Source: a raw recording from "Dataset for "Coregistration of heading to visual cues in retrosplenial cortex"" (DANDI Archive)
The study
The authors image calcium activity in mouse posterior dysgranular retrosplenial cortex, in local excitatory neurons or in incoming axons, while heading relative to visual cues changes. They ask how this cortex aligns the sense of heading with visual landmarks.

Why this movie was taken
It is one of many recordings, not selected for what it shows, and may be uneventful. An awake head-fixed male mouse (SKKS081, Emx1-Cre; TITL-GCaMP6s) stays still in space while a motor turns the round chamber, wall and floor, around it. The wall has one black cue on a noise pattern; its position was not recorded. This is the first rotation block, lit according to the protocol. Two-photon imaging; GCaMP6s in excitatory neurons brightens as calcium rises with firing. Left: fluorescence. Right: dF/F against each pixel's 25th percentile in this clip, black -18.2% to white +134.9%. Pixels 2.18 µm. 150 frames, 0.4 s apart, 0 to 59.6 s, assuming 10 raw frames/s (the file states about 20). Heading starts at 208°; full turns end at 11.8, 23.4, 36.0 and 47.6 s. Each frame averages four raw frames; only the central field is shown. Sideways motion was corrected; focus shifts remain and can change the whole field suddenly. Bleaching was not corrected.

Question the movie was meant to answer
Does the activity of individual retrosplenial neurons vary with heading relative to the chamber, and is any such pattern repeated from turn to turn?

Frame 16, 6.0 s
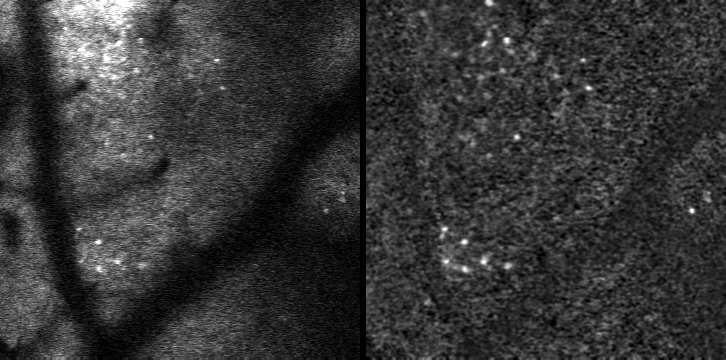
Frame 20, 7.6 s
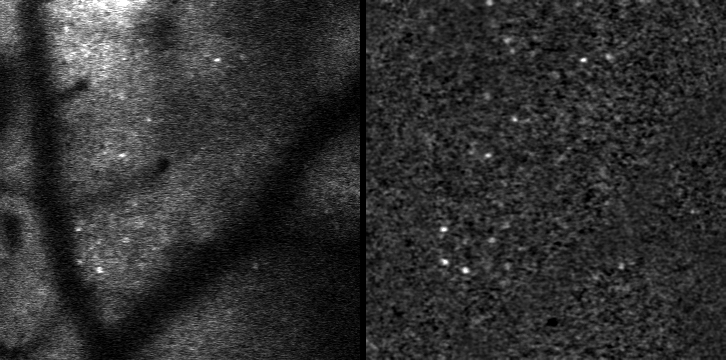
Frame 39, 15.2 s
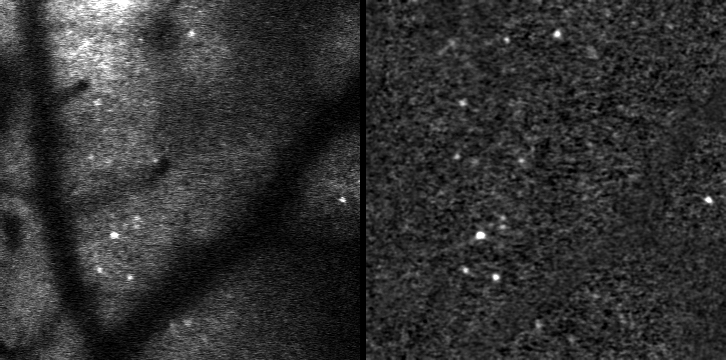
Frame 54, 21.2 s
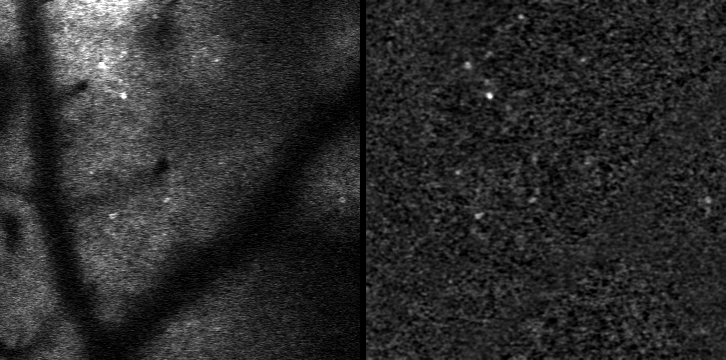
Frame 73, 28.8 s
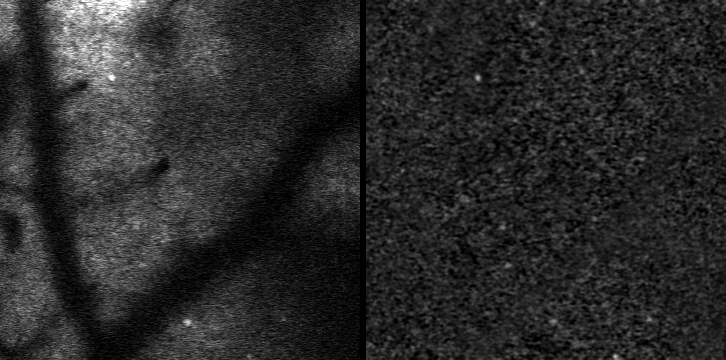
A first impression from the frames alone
The best heading-locked sites may be segments of one or two neurons rather than four independent cells. Seen: the sites rise together near 6.0-6.4, 18.0-18.4, 29.6-30.4 and 42.4 s, and faintly at 54.4 s. They lie along a shallow line, and at 29.6 s faint threads link them while the third site is stretched along the line. Two sites return at the same position each time. The third is slightly displaced at 29.6 s compared with 6.0 and 42.4 s, so different segments may light on different turns. Established: backpropagating spikes or dendritic calcium events can light several parts of one arbor almost together. Inference: the strongest evidence for tuning may come from one strongly tuned neuron, or from a dendrite with branch-specific activation, so counting sites as cells would overstate how many cells are tuned.

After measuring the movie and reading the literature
Spots firing together: one neuron or several, unresolved
Three brain spots lit up together on all five turns of the chamber, so closely that they could be parts of one nerve cell, but other spots in the same row came and went separately, and these movies cannot decide whether those three are one cell or several cells sharing a preferred direction.

The question is whether a row of heading-locked spots is several neurons or pieces of one. The tests that would decide it, a z-stack or tracing of a sparsely labelled cell, cannot be run on these movies. What follows narrows the possibilities without closing them.

Three spots, A, B and I, brighten near heading 40° on all five turns, clearly on four and weakly on the first, when the whole field also brightened. They are among the four most reliable of 201 sites. Their correlations are 0.65-0.77, and 0.83-0.91 once frame noise is allowed for. That is near the 0.92 reported for branches of one layer 5 neuron, so one neuron remains possible for these three.

The rest of the row does not follow them. C is clear on three of five turns, H on two and C' on one. The displacement of the third spot at 29.6 s is real, and best read as C' lighting beside C: the two are poorly correlated in both recordings. The whole row is therefore unlikely to be one neuron.

High correlation alone cannot show a shared cell in this tissue. E and J, 208 µm apart, reach 0.87 after the same correction, and strongly correlated pairs are about as common at 40 µm as beyond 300 µm. A and I also change their relative brightness from turn to turn.

A second recording of the same field helps less than I first thought. With careful alignment, A, B and H fail to reach the random-site level on all five passes, while I reaches it once and J twice. Activity near B and C there is 3.0-4.6 pixels from the original sites on most events, probably neighbouring sources. It parts J from A on two passes and I from A on one, but says little about A against B.

Threads are faint. No significant one joins A to B, but one of 0.1 dF/F would have been missed. H and I are joined on one turn, and a process leaves C/C' on three.

Four-frame averaging smooths onset order over 0.4 s, and reduction to 2.18 µm pixels would hide thin threads; a one-minute excerpt gives only five turns. These limits could make several cells look simultaneous, or hide a link. They would not create events at fixed sites.

My reading is separate sources sharing a heading, about 60%, with A, B and I as one neuron at about 30%. The general warning about counting segments as cells is in print; the passages I read of the source paper describe no such check.

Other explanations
1. One neuron lighting A, B and I: about 30%. For: 5 of 5 joint turns, noise-corrected r 0.83-0.91, A-B residual r 0.53, shared small rises near 36.8 and 51.6 s, B elongated along the row, thin streaks at A beside weak B activity at 9.2 s in rec_16005618. Against: changing A-to-I size ratio, one I event with weak A, no significant A-B thread; a thread of 0.1 dF/F would be missed.

2. One neuron lighting the entire row, including C and H: about 5%. Against: dropouts on 2 and 3 of 5 turns.

3. Branch-specific activation explaining those dropouts: about 5%. Branch-specific events were under 3% in PMC6974354 (visual cortex), so a guide only.

4. Motion or focus producing the events: under 5% at the four later events; the first is less secure.

5. Shared population drive or arousal inflating the correlations: likely in part, not separable here.

6. A different focal plane hiding sites in rec_16005618: about 15%; texture argues against, but weak signals would be sensitive.

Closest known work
Nearest: PMC12121936 (opened, passages). It states that ungrouped segments of one neuron are overrepresented and confound results, and groups them by correlation. Same concern; tested on hippocampal axons.
PMC11893454 (opened, passages): correlated retrosplenial dendrite ROIs clustered into single units. Same area; dendrite imaging, context exploration.
PMC6974354 (opened, passages): layer 5 tuft branches, r 0.92, under 3% branch-specific. Different area, sparse labelling.
PMC10082791 (opened, passages): the same data; shared heading tuning, no duplicate check in the passages read.
PMC8970296 (opened, passages): cells repeated across planes.
Left as new: only this unresolved three-site case.

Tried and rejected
My first draft said that rec_16005618 refutes the one-neuron reading. Realigning to (-0.92,-1.62) px and counting passes withdrew that: B's signal at 33.2, 46.8 and 59.2 s lies 3.5-4.6 px off the main-movie site, and C's at 33.6 and 59.2 s lies 3.0-4.3 px off, so these are probably neighbouring sources. The drop in A-B correlation there (0.78 to 0.18) mainly reflects silence. Noise correction raised A-B to 0.91, against my reading. Half-site correlations (0.98-0.99) were useless as a noise estimate because neighbouring pixels are smoothed together. Correlation outside the preferred heading, A-B 0.35 against 95% and 99% levels of 0.31 and 0.57: inconclusive. Minimum-cost paths: A-B not exceptional. Injected threads of 0.3 dF/F gave z 2.9-5.5; 0.1 would be missed.

